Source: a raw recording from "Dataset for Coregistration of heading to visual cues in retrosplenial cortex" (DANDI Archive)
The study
Awake mice are head-fixed under a two-photon microscope in an air-floated circular chamber with visual cues on its wall. A motor turns the chamber and the mouse walks along with the floor, so its heading relative to the cues changed while its head stays still. The authors ask how retrosplenial cortex relates the sense of heading to visual landmarks.

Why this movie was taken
It is one of many recordings, not chosen for what it shows, and may be uneventful. Female mouse SKKS089 (TITL-GCaMP6s, Slc17a7-Cre) expresses GCaMP6s, brighter when a neuron fires, in excitatory cell bodies and neuropil of retrosplenial cortex. One grey fluorescence panel, 380 x 380 pixels, 2.18 µm per pixel (about 830 µm across). The clip is 180 frames, 0 to 53.7 s, about 0.3 s apart, each averaging 3 raw frames, binned 2x2 and lightly smoothed; brief changes are blurred. It is an excerpt (raw frames 4959-5498 of 7550). Contrast is fixed; no motion or bleaching correction is stated. Chamber still 0.0-3.8 s, turning 3.9-53.7 s at about 19 degrees/s; full turns completed at 22.8 and 41.8 s. Whether lights were on is not recorded. The picture may be rotated or mirrored.

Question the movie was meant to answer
Does the fluorescence of retrosplenial neurons vary with chamber rotation or with the mouse's heading relative to the cues, and if so, where and when?

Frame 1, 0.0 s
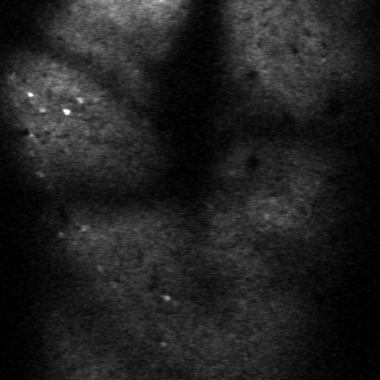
Excitatory neurons of retrosplenial cortex lie here in a mesh of dendrites and axons, the neuropil, and both carry GCaMP6s. Spikes let calcium into a neuron and the sensor brightens, then fades over about a second or more, so it reports recent firing rather than single spikes. From other work, retrosplenial cortex is tightly linked with visual areas and receives head-direction signals from the anterior thalamus, and some of its cells fire at particular headings or landmarks [PMC10932540]. Turning the chamber will change the cues facing this mouse and make it walk, while its fixed head gives the vestibular organs no rotation to sense. Heading, vision and locomotion could therefore all drive these cells.

The chamber is still now, and few cells stand out. Two very bright bodies, roughly 10 and 15 µm across, and a few dimmer ones, soma-sized, lie in one patch of cortex, with a few more scattered across the tissue beyond the neighbouring dark band. They may have fired recently, or may simply hold much sensor or calcium; one frame cannot say. Elsewhere diffuse neuropil dominates, pitted by small dark spots, probably quiet or unlabelled somata and small vessels. The broad dark trunk and its branches are probably surface veins, perhaps the midline sinus, absorbing light and hiding the neurons beneath.

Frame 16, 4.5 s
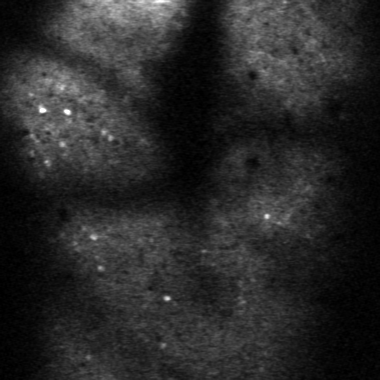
Retrosplenial cortex brightens as a whole just after the chamber starts turning, while a set of excitatory neurons becomes active. Neuropil rises by roughly a fifth within 0.6 s of onset in most patches on both sides of the broad dark trunk, so much of the tissue is receiving a shared drive. Over the same time a formerly dim soma beside the steady bright one becomes just as bright, several others in that patch stand out, and another lights up across the trunk. GCaMP6s rises within a few hundred milliseconds, so recent firing fits this timing. The moving cues, the start of walking or arousal could each recruit these cells; one onset cannot separate them or show heading tuning. A small shift in depth as the mouse starts walking could also bring some somata into focus.

Before the turn, activity was already uneven: one of the two brightest somata lost about half its signal in 1.5 s and kept fading, as expected when calcium clears after firing, so its brightness was not simply high sensor content. Its bright neighbour hardly changed, suggesting sustained firing or persistently high calcium or sensor content.

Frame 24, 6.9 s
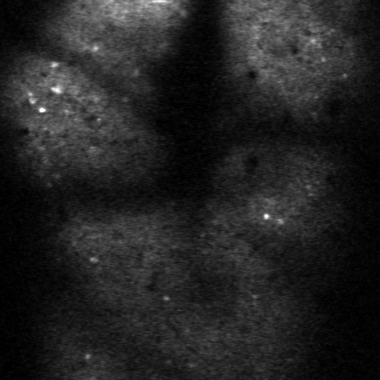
As the mouse passes through roughly 45 degrees of heading, one set of excitatory neurons gives way to another while the shared brightening lasts and then ends. Neuropil stays high until about 6.3 s and drops toward its earlier level by 6.9 s. In the most active patch, one of the two somata that were equally bright at 4.5 s, the one that had been bright at rest, fades almost to neuropil level over about 2 s, as calcium clears once firing slows or stops, while its partner stays bright. A nearby cell, or tight pair of cells, is bright by 5.4 s, a cluster close by follows by 5.7 s, and others at the patch edge and across the adjacent vein by 6.0-6.6 s. Across the broad dark trunk, the bright cell persists and a neighbour joins it, while several somata elsewhere fade.

Neighbours rise and fall at different times, which a single shared signal does not explain by itself. Vessels keep their places sideways, but that does not exclude a slow drift in depth. Staggered firing fits heading or cue tuning, but walking responses with varied delays remain possible. Tuned cells should fire again near 24-26 s, one turn later.

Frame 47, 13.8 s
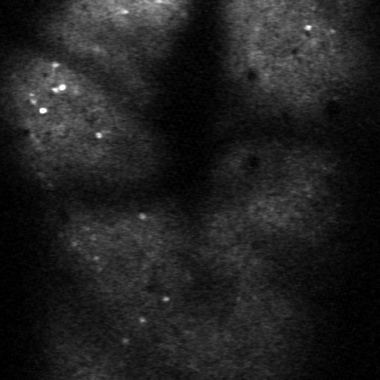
Activity passes to further excitatory neurons as the mouse turns from about 60 to 190 degrees. The cell across the broad dark trunk, bright since turn onset, fades into neuropil by about 10 s, so its firing was probably tied to onset or the early headings. A soma in another patch across the trunk brightens by 9.0 s and stays bright. In the most active patch, a cell touching the one bright at 6.9 s lights up at 9.3-10.2 s while that neighbour dims, showing two separately timed cells; a more distant soma joins by 11.4 s. Several scattered cells beyond the dark band also rise at 10-13 s, some already fading.

Shared drive also returns twice, briefly: neuropil brightens by about a tenth in every patch near 11.1 s and again near 13.2 s, the second with a tissue jerk of about 2.5 µm, which suggests bouts of body movement. The turn speed is constant, so staggered recruitment could reflect heading or cues, though these bouts may shape it. The persistently bright soma shows no heading preference so far. If tuned, the 9.3 s and 11.4 s cells should return near 28 and 30 s.

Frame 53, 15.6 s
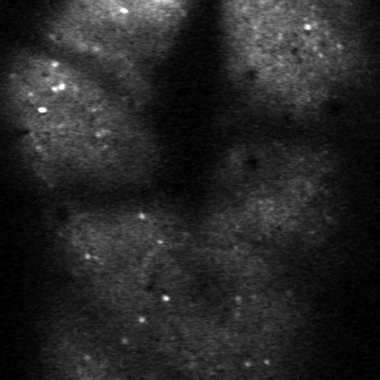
Many excitatory neurons, along with the surrounding neuropil, become active together as heading passes roughly 210-225 degrees, a stronger version of the two brief shared brightenings before. From about 15.0 s the neuropil brightens over 0.6 s in the patches on both sides of the broad dark trunk. Several somata appear beyond the dark bands from 15.0 s, others follow by 15.3 s, and a soma in the patch across the vein from the most active one brightens sharply.

Such breadth suggests a shared input, probably a walking or arousal change or a salient cue coming into view. At 15.3 s the tissue also shifts by about 2 µm and the pattern of small dark spots changes, then largely recovers by 15.6 s. The imaging plane therefore probably dips to another depth for an instant, and some somata seen only at 15.3 s belong to that depth. The neuropil is still rising when focus has recovered, so the shared drive itself looks real. Not every cell joins: the soma recruited at 11.4 s has been fading since about 14 s and only flickers back at 15.6 s, while the persistently bright one barely changes. If this surge is tied to heading or a cue, it should recur near 34 s; a one-off bout of movement need not.

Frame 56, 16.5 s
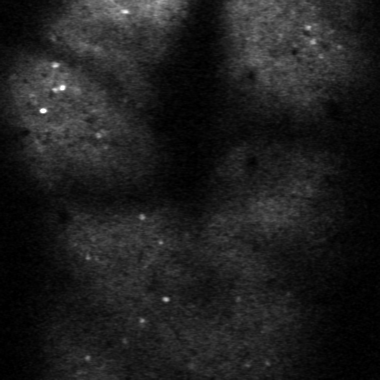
The shared surge is ending as heading passes from about 225 to 240 degrees: neuropil dims within 0.9 s on both sides of the broad dark trunk, and many somata recruited at 15.0-15.3 s beyond the dark bands fade with it. A common drive has probably stopped, leaving calcium to clear, so the surge looks like a brief burst rather than a lasting change of state. Half the gain is lost in about half a second, within the 0.4-0.65 s half-decay reported for GCaMP6s in transgenic mice [PMC4177405], so firing alone can explain it, although the tissue shifts again by about 2 µm.

Individual neurons still follow their own course. Across the trunk, the bright soma active since about 9 s loses half its signal by 16.5 s, while a cell about 30 µm away rises from 15.9 s. A soma far beyond the dark band also brightens slightly. The persistently bright cell looks unchanged, though display saturation could hide modest dimming. The newly bright cell also rose modestly after turn onset, in step with the earlier shared brightening, so a delayed response to shared drive explains it as well as heading or cue tuning does; the next turn must test it.

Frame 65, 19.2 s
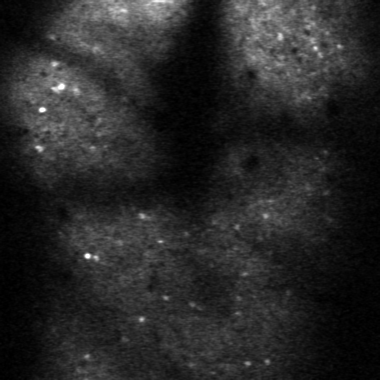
Individual excitatory neurons first hand activity on as heading passes about 240-270 degrees, then another shared surge begins near 290 degrees. Beyond the dark band, a faint soma brightens sharply by 17.4 s as another there fades; across the broad dark trunk, a soma lights up at 18.0 s, then dims by 19.2 s. In the most active patch, a cell at its far edge rises from 18.0 s. These separate time courses could still reflect heading or cue tuning, though the trunk cell's loss coincides with a change of focus.

At 18.6 s the tissue jumps by about 3.5 µm, the persistently bright soma and others dim together while different cells appear, and this largely reverses by 19.2 s. A brief focus shift from body movement explains that better than firing.

By 19.2 s neuropil is brighter on both sides of the trunk, and more somata stand out. It had not brightened while focus was off, so refocusing alone did not produce the surge. A surge returning within four seconds at another heading, straight after movement, favours bouts of walking or arousal, though a second cue could contribute.

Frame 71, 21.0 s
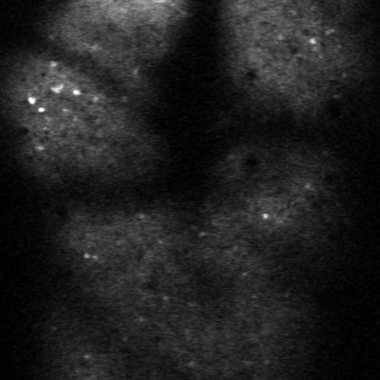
The shared surge subsides as heading passes from about 290 to 325 degrees, while a smaller set of excitatory neurons stays active. Neuropil peaks at 19.5 s and dims over about 1.5 s on both sides of the broad dark trunk, and many scattered somata beyond the dark band fade, including a bright one with a dimmer neighbour. This gradual loss fits calcium clearing after a common drive weakens, so the surge again looks transient.

In the most active patch, a soma at the far edge appears at 19.5 s and is very bright by 20.1 s, and another brightens sharply at 19.5 s; both stay bright as the neuropil dims. Across the trunk, one soma strengthens by about 20 s, as does another beyond the dark band. Opposite changes at nearly constant vessel positions argue against a uniform dimming or focus loss. These cells start with the surge and outlast it, and the edge soma and the trunk soma also rose after turn onset, so lasting responses to the shared drive are as likely as heading or cue tuning. Toward 21.0 s the soma that was bright at rest begins to return, as the chamber nears its starting heading. If the surge cells are tuned, they should return near 38.5 s.

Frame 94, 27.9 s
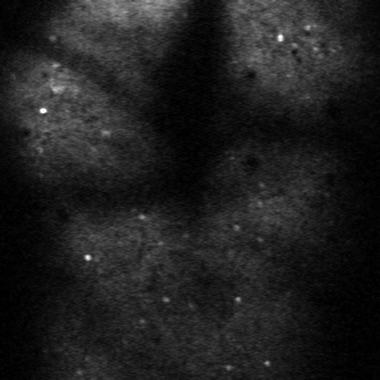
The mouse begins its second turn, and one excitatory neuron repeats at the same heading, while most others do not. In the most active patch, the soma that was bright at rest, at the starting heading, returns from about 21.3 s, peaks at 22.8 s exactly as that heading comes round, and is nearly gone by 25.5 s. Its earlier fade, complete by 6.9 s, covered a similar span of headings. The chamber never stopped, so turn onset cannot explain this return; heading or its cues could, though one repeat is weak evidence.

Other cells fail the test. Across the broad dark trunk, the soma that rose near 90 degrees on the first turn is bright by 22.8 s, about 100 degrees early, and another joins strongly by 25.5 s; neither is the cell that lit up at turn onset. That one is only weakly bright at 23.4 s, during a brief shared brightening near 10 degrees. The cell pair expected near 24.3 s stays weak until 26.1 s, then jumps within 0.3 s during another shared surge, near 60 degrees, that follows a small focus change at 25.5-25.8 s. Cells active at 320 degrees have largely faded by 25.5 s. These surges again favour bouts of walking or arousal. Repeats near 42 s would strengthen the case for the one matching soma.

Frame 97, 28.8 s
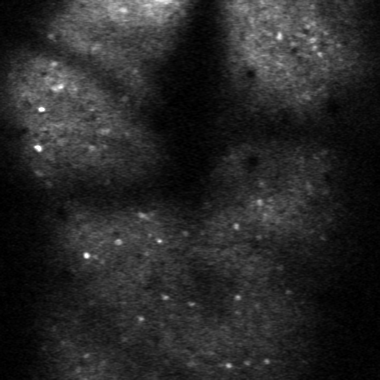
Another shared surge begins among excitatory neurons as heading passes about 110 degrees. By 28.8 s neuropil brightens on both sides of the broad dark trunk, and several somata beyond the dark bands stand out. Earlier surges came near 10, 60, 220 and 290 degrees and only a few seconds apart, so walking or arousal explains them better than heading does.

In the most active patch, a faint soma near the edge brightens from 28.5 s and is among the brightest by 28.8 s, and a cell in the cluster also rises. The latter is the one that was bright at 5.4-9 s and that jumped in the surge at 26.1 s, so it is following shared drive. The cells actually predicted for about 28 s fail to return: the touching neighbour stays weak, and the soma across the trunk, already bright since 22.8 s, is fading.

The tissue shifts by about 4-5 µm at 28.5 s, and some small dark spots across the trunk blur. A neighbouring cell or pair peaks then and dims within 0.3 s, too fast for GCaMP6s decay. The imaging plane therefore probably dips briefly just before the surge, as at 18.6 s, while the wide neuropil rise that follows looks like real activity.

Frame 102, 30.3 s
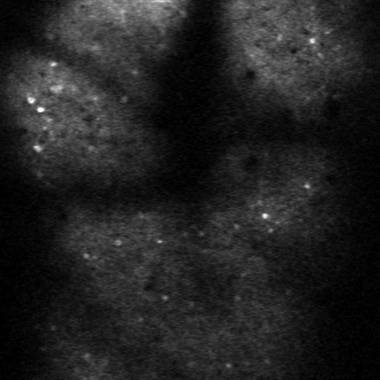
The shared surge peaks near 29.1 s and subsides as heading passes from about 115 to 140 degrees, while a few excitatory neurons become and stay strongly active. Neuropil dims gradually on both sides of the broad dark trunk, and many somata beyond the dark bands fade by 30.3 s, as expected when a common drive stops and calcium clears.

In the most active patch, a soma next to the persistently bright one appears at 29.1 s and peaks near 29.4-29.7 s, while the edge cell recruited at 28.8 s dims slowly. Across the trunk, a soma in one patch brightens at 29.1 s, and so does the one in the patch beyond the dark band that had lit up at turn onset. All three also rose within a second of the surge near 290 degrees, so they follow the shared drive at quite different headings, which argues against heading tuning for them. The cell recruited at 11.4 s, predicted here, does not return; the new soma lies about 160 µm from it.

Across the trunk, another soma about 70 µm from the brightened one dims by a third within 0.3 s as focus recovers, so its loss is probably a depth effect rather than calcium clearance.

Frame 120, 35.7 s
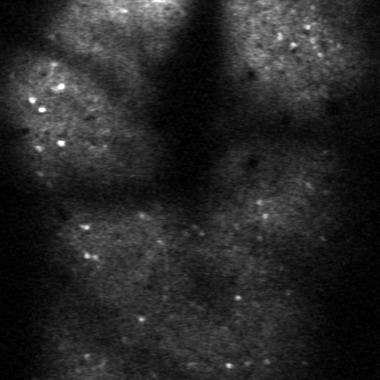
Excitatory neurons hand activity on again as heading passes from about 140 to 230 degrees, then another shared surge appears by 245 degrees. A small shared brightening passes near 31.2 s; neuropil then stays fairly low through 34.8 s, so the surge predicted near 34 s is absent at its earlier heading. Its appearance by 35.7 s, where the first-turn surge was already ending, better fits walking or arousal.

Against that low background, one soma across the broad dark trunk fades by 32.1 s, a nearby one is bright by 33.0 s, and two more join by 33.9 s. The soma bright by 33.0 s, near 175-190 degrees, is the one that rose near 90 degrees on the first turn and near the starting heading on the second. Three rises at three headings speak against heading tuning for it.

At 35.1 s focus slips again for an instant: small dark spots change, and that soma loses half its signal in 0.3 s. In the most active patch, the neighbour of the persistently bright soma fades by 33.9 s, then returns with the surge as it did near 19.5 and 29.1 s, and another soma lights up between 34.8 and 35.7 s. Both suit shared drive.

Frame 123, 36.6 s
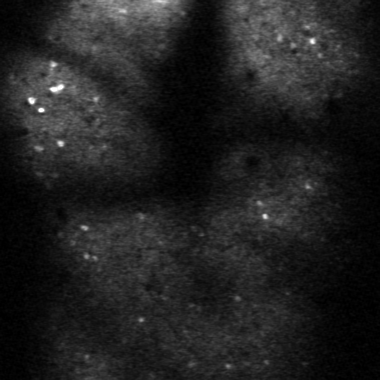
The shared surge ebbs as heading passes from about 245 to 261 degrees, while a few excitatory neurons become more active. Neuropil across the broad dark trunk dims, and several scattered somata beyond the dark bands lose signal step by step through 36.6 s, as expected if common drive weakens and calcium clears. A focus change may add to this, since the tissue shifts by about 2 µm.

In the most active patch, a faint cell touching a bright soma rises progressively from 36.0 s and rivals it by 36.3 s, a pace that suits GCaMP6s and renewed firing. Across the trunk, one soma brightens at 36.0 s and stays bright as its neighbours fade; in the patch beyond the dark band, another strengthens at 36.0 s and persists. Opposite changes among neighbours show that the cells differ in their inputs or in how long they answer a common one. The same three cells rose soon after the surges at 19.2 and 28.8 s, near 290 and 115 degrees, so they keep time with the surges rather than with heading.

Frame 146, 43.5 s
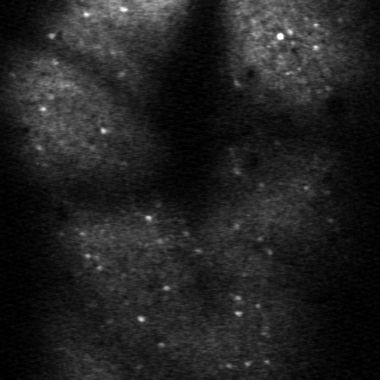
The mouse completes its second turn, and the soma that was bright at rest returns a third time near the starting heading. In the most active patch, this neighbour of the persistently bright soma reappears at 40.8 s and peaks at 41.7 s, within a few degrees of the heading where it peaked at 22.8 s. Heading or cue tuning is a fair reading for this one cell, although this response is weaker and a focus change cuts it off at 42.9 s.

Elsewhere in the patch, several somata and the neuropil dim by 37.8 s, partly recover at 39.0 s, then fade again by 40.2 s, which suits a weak shared drive. The strong activity predicted there near 320° does not clearly return, weakening that case for tuning. A soma nearer the broad dark trunk rises by 41.1 s, and one across the trunk becomes very bright by 42.0 s; the latter is neither the cell of 4.5 s nor the one already bright at 22.8 s.

By 43.5 s many somata appear beyond the dark bands and across the adjacent vein. The persistently bright soma falls to about half, small dark spots change and the tissue shifts about 4 µm, while neuropil has barely brightened. A move to another depth explains most of this appearance.

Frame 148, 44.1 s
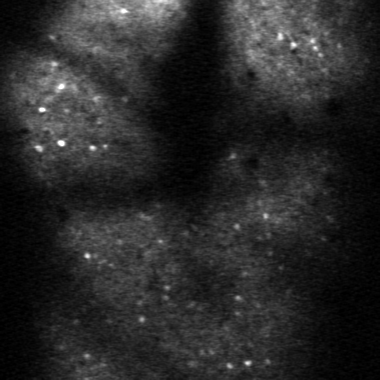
A strong shared surge begins as heading passes about 32-44°, just as the imaging plane moves back toward its earlier depth. Neuropil brightens by roughly a quarter from 43.2 to 44.1 s in the most active patch and clearly on both sides of the broad dark trunk. It had not dimmed while focus was off, so refocusing cannot account for the rise; walking or arousal probably drives it, as in earlier surges.

Much of the turnover of single cells is nevertheless a depth effect. In the most active patch, the persistently bright soma, at about half its signal at 43.2-43.5 s, is fully bright again by 43.8 s, while another soma nearer the trunk almost vanishes over the same steps. Beyond the dark band, a bright soma also dims sharply within 0.3 s, too fast for GCaMP6s clearance. Across the trunk, the cell bright since 42.0 s stays bright until 43.8 s, then drops by over a quarter at 44.1 s as neighbours appear, so it owed part of its brightness to focus.

In the most active patch, several somata rise stepwise through 43.8 and 44.1 s to become very bright. Firing and refocusing probably both contribute, since these cells keep climbing after focus has largely recovered.

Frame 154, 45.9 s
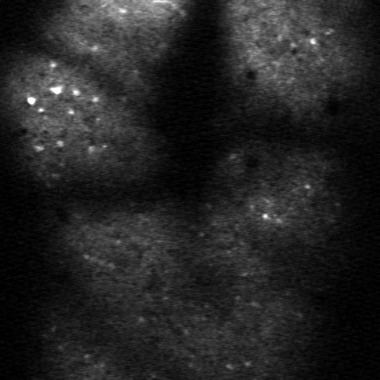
Excitatory neurons hand activity on again as heading passes from about 44 to 78°, this time at a pace that fits firing better than refocusing. In the most active patch, an edge soma appears at 44.4 s and grows brighter to 45.9 s, a cell touching another bright soma lights up at 44.4 s and persists, and two more join by 45.6-45.9 s. Meanwhile a row of somata in the same patch fades over about 1.5 s, as calcium clears, and the persistently bright soma itself loses over a third of its signal. Opposite, gradual changes among neighbours suggest that they differ in drive or in how long they respond.

Across the broad dark trunk, one soma outlasts its fading neighbours; in the patch beyond the adjacent dark band, one strengthens and another appears by 45.3 s. Scattered somata beyond the bands mostly dim with the slowly falling neuropil, so the shared surge is ending. One there drops within 0.3 s at 44.4 s, so some refocusing probably lingers.

The edge soma was also active near these headings at 5-6 s, but it came up as well at 19.5, 29.1 and 35.7 s, each time within a second of a shared surge and at very different headings. It therefore follows the surges more closely than heading or cues.

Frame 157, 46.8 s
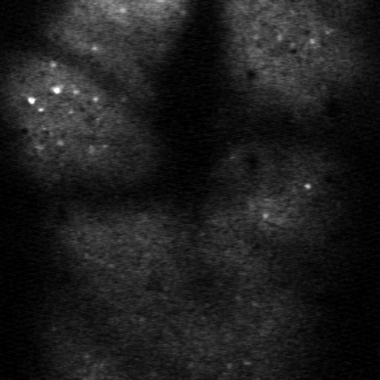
Shared drive keeps weakening as the mouse turns from about 78 to 95°, leaving only a few excitatory neurons strongly bright. Neuropil dims over 0.9 s on both sides of the broad dark trunk, and the faint somata beyond the dark bands sink toward background. In the most active patch, the edge soma and the cell lit at 44.4 s beside another bright one hold, while several neighbours fade and the persistently bright soma declines further, to about half its level at 44.1 s. So that soma is not fixed in brightness: its calcium falls too, and a constant store of sensor cannot explain it. These stepwise losses fit calcium clearing after firing slows, although a small focus change could add to a decline this widespread.

One neuron runs against that trend. In the patch beyond the dark band across the trunk, a soma brightens by 46.2 s and stays bright, while a neighbour about 110 µm away dims by 46.8 s. Opposite changes so close together suggest separate inputs or different delays rather than one shared signal alone. The brightening cell lies in a different patch from the soma that rose near 9 s, and it also brightened a second or so after earlier surges, so it gives no support for heading tuning.

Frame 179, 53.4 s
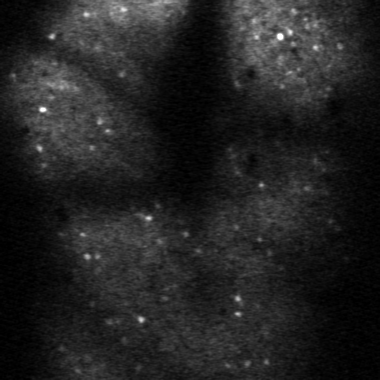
Single excitatory neurons hand activity on as heading passes from about 95 to 190°, then many somata appear by 220°. In the most active patch, the edge soma fades by 48.9 s while the persistently bright soma, dimmest at 47.4 s, recovers by 49.5 s. The soma beside it, bright at the starting heading on earlier passes, lights up strongly at 49.8 s, near 155°, then fades. That is almost opposite its earlier heading, so any tuning to the starting heading is not exclusive. Across the broad dark trunk, one soma is bright by 48.9 s and another joins by 51.3 s. The first rose near 90, 350 and 175° before and now near 120°, which again speaks against heading tuning.

Beyond the dark bands, several somata build from 50.1 to 52.2 s. One far beyond them, active at about 165-200°, was also active near 175-220° on both earlier turns and is a candidate for heading or cue tuning.

From 52.8 s the small dark spots blur, a bright pair and the neighbour of the persistent soma vanish within 0.3-0.6 s, and other somata appear, much as at 43.5 s. The persistent soma dips by about a third and is back by 53.4 s. A depth change therefore explains most of the broad appearance, though neuropil across the trunk has just begun to brighten.

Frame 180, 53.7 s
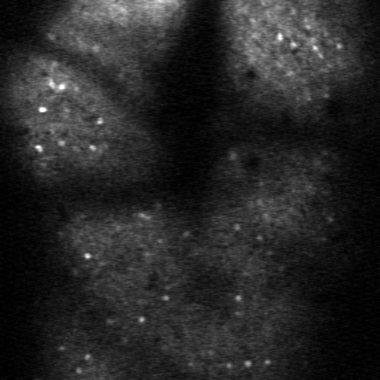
A new shared surge begins as heading passes from about 220 to 230°, while the imaging plane moves back toward its earlier depth, as at 44.1 s. Neuropil brightens by roughly a tenth or more in 0.3 s in every patch on both sides of the broad dark trunk. Such a rise did not accompany the focus change itself, so shared firing probably drives it. The first surge of this kind to follow a focus dip, at 15.6 s, came near the same heading, but surges have come at many headings, so walking or arousal remains the better explanation.

Most of the turnover of single cells reflects focus. In the most active patch, a pair of somata missing since 52.8 s returns within 0.3 s, small dark spots sharpen, and a soma nearer the trunk vanishes, while the persistently bright soma was already back. Several somata across the adjacent vein and beyond the dark band also disappear, faster than GCaMP6s signal usually fades, while vessels barely move sideways. Much of the broad appearance at 53.4 s was therefore defocus, not recruitment.

Overall, neurons fire at staggered times during rotation, but most keep time with shared surges or with depth rather than with heading. One or two cells repeat near a heading, which leaves heading or cue tuning possible but unproven in this clip.

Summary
Excitatory retrosplenial neurons take in calcium when they fire and GCaMP6s brightens, so each soma reports its own recent activity and the neuropil reports pooled local activity. Few cells stood out at rest (0.0 s). Within 0.6 s of turn onset the whole field brightened and several somata lit up (4.5 s), and activity then passed between neighbours over seconds (6.9-13.8 s). Shared brightening returned every few seconds, strongly near 15.6, 19.5, 26.1, 29.1, 35.7, 44.1 and 53.7 s and more weakly near 11.1, 13.2, 23.4 and 39.3 s, probably reflecting walking or arousal. Just before most of the strong ones, at 15.3, 18.6, 25.8, 28.5, 35.1, 43.2 and 53.1 s, the tissue jerked and the focus slipped for an instant, swapping which cells were visible. Axial shifts of several microns accompany movement in other awake-mouse imaging [PMC7318612].

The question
The movie answers partly. Fluorescence varies during rotation, on both sides of the trunk, but mostly with the shared surges and with focus, not with heading. The surges came near 10, 60, 115, 220, 245 and 295°, and similar ones occur while the chamber is still in recordings from other mice in the study. Taken together, about 185 somata were no more alike one full turn later than at other separations, and a 360° rhythm fitted single cells no better than wrong rhythms did. Many cells that seemed tuned simply followed the surges: an edge soma in the most active patch rose at 5.4, 19.5, 29.1, 35.7 and 44.4 s. One soma across the trunk rose near 90, 350, 175 and 120°. Two cells are exceptions worth testing. One was bright at the starting heading at rest and again at 22.8 and 41.7 s, and another, far beyond the dark band, was active near 165-220° on all three passes. Chance could supply two such cells among so many, and the first also fired near 155° at 49.8 s. Heading or cue tuning therefore remains possible but unproven with under three turns, no walking record and uncertain lighting.

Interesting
1. Shared surges follow a tissue jerk and ignore heading, so a common input, perhaps walking or arousal, may ride on individual responses. Fairly sure of the pattern, moderately sure of the cause. Record running and pupil size, and compare bouts at matched headings.

2. Two sets of somata alternate. One set lights up with each surge and fades over seconds; the other appears just before the surge, when focus slips, and vanishes as it recovers. The second set probably lies at another depth; the first may mix firing with a slow return of the brain to its resting depth. Fairly sure of the second, less of the first. Use volumetric imaging with a calcium-insensitive red marker, including still periods before and after turning.

3. The soma bright at rest returned within a few degrees of the starting heading twice, yet also fired nearly opposite it. It might respond to cues seen from both directions, or to something unrelated. Low confidence. Track it over many turns, reverse direction, start elsewhere, and rotate or darken the cues.

